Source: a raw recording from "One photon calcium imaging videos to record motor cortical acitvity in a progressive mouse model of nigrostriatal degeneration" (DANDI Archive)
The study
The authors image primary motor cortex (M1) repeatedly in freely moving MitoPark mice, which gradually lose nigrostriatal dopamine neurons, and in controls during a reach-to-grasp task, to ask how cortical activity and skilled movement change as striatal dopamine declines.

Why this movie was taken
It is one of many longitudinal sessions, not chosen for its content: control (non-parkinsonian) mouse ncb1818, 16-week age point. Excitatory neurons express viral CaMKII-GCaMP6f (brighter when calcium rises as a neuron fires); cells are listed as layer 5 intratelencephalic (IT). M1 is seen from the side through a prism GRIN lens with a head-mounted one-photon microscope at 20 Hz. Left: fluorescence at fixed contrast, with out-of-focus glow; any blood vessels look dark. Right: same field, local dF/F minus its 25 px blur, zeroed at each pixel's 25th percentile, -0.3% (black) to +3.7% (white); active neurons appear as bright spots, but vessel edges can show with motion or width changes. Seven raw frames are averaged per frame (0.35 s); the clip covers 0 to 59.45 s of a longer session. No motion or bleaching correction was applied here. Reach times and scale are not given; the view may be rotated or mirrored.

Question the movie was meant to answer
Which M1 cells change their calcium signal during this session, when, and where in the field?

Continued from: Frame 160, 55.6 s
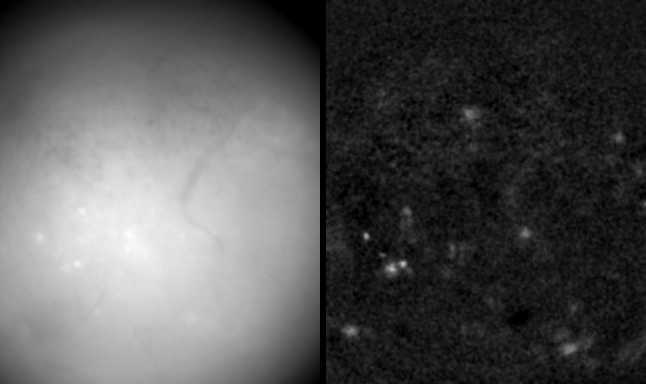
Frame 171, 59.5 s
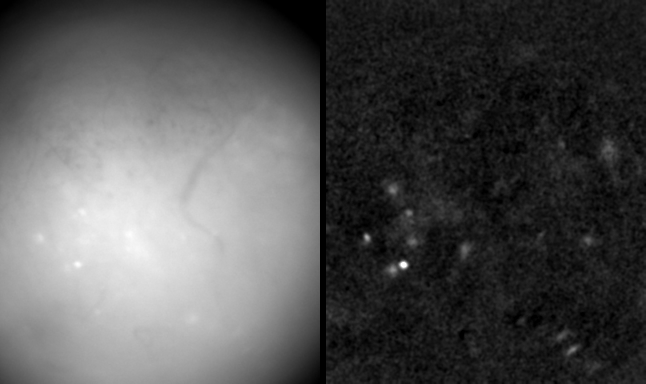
Three neurons fire nearly together, then decline, so the wind-down of the two dominant left cells was only another lull. The lower-left soma jumps from modest to saturated dF/F between 56.3 and 57.0 s, while the far-left neuron climbs more gradually to about 57.4 s. A central source is faint at 56.3 s and peaks with them, joined by a weaker one above it. Shared input could align these bouts, but chance overlap is possible. The lower-left soma stays saturated at 59.5 s though shrinking, suggesting continued spiking; its softer neighbour fades independently.

The upper-field, far lower-left and bend sources fade by about 57.4 s. At the lower right, one elongated cell peaks near 57.0 to 57.4 s with a dimmer companion, then weakens.

A diffuse patch above the lower-left soma at 58.8 s gives way to several weak spots, and a blurred source appears at far right by 59.5 s. Vessel edges show at 58.1 to 58.8 s, so these late signals are less secure. Activity remains sparse at the clip's end.

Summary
This is a sparse population of M1 excitatory neurons, listed as layer 5 IT, in which spiking admits calcium and GCaMP6f brightens. Over about a minute, small and changing sets of neurons fired while most of the field stayed quiet: about 3 to 11 of some 108 detected sources were clearly raised at any moment. The lower-left soma, dominant at 0 s, wound down by about 5 s and stayed silent to about 20 s, while its touching neighbour was active. It fired again near 21, 26.6, 35, 42 and 46 s, the last bout lasting until about 54 s, and once more at 57 s.

In between, a pair nearer the field's centre fired together near 8.4 and 11.5 s, a column left of the vessel bend was active at 23 to 28 s, and one neuron beside the bend peaked near 39 to 41.6 s. Many bouts outlasted the briefest transients here, which halved in under 0.75 s, so spiking probably continued or tapered. Some onsets nearly coincided, as at 57 s. Whether the whole field also rose and fell together is open: raw brightness drifted from about 4.5% above its median at 24.8 s to 3.6% below at 46.9 s, but the dF/F view removes field-wide change and blood or focus could cause it.

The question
The movie answers this partly. It clearly shows several cells changing, with timing to about 0.35 s: the lower-left soma (0, 27.6, 59.5 s), its touching neighbour (12.6, 52.1 s), the central pair (8.7, 12.6 s), the column (25.5 s), the neuron beside the bend (39.9 s) and the far-left neuron (37.1, 47.6 to 54 s). Sharp active somata lie mainly in the left and lower field. The upper field gives mostly diffuse signals.

Blurred sources, overlapping cells and motion at the vessel (5.9, 35.7, 39.9 s) prevent a complete list. One minute without reach times cannot link firing to behaviour, cover the whole session or address dopamine loss.

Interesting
1. The lower-left soma probably shows its dendrite. A thin process follows the same path below it at 0, 21, 27 and 48 to 49 s, and its signal tracks the soma (correlation 0.65; displaced lines reached at most 0.57). Parallel processes appear below another soma at 21 s and the far-left one at 48 s. They fade before the somata, as layer 5 dendrites do in visual cortex (PMC6974354). A shared direction favours apical dendrites, with fair confidence. Two-photon imaging or sparse labelling could trace them.

2. Neighbours differ in how they share firing. The lower-left soma and its touching neighbour are uncorrelated over the clip: the neighbour was quiet from about 25 to 45 s through several of the soma's bouts, yet both are raised near 52 s, so strict mutual inhibition is unlikely. The central pair shared two bouts, but the upper cell fired alone at 18 s and the lower nearly alone at 27 s. Separate, partly shared inputs are plausible. Source-separated traces over the full session, then paired recordings, could test this.

3. The lower-left soma repeats long bouts after irregular lulls. This could reflect recurring movements, behavioural state, intrinsic excitability or unusually high indicator expression. The repetition is secure; the cause is unknown. Aligning bouts to video and reach times, then following this cell across sessions, would help, as would electrophysiology to relate calcium to spikes.

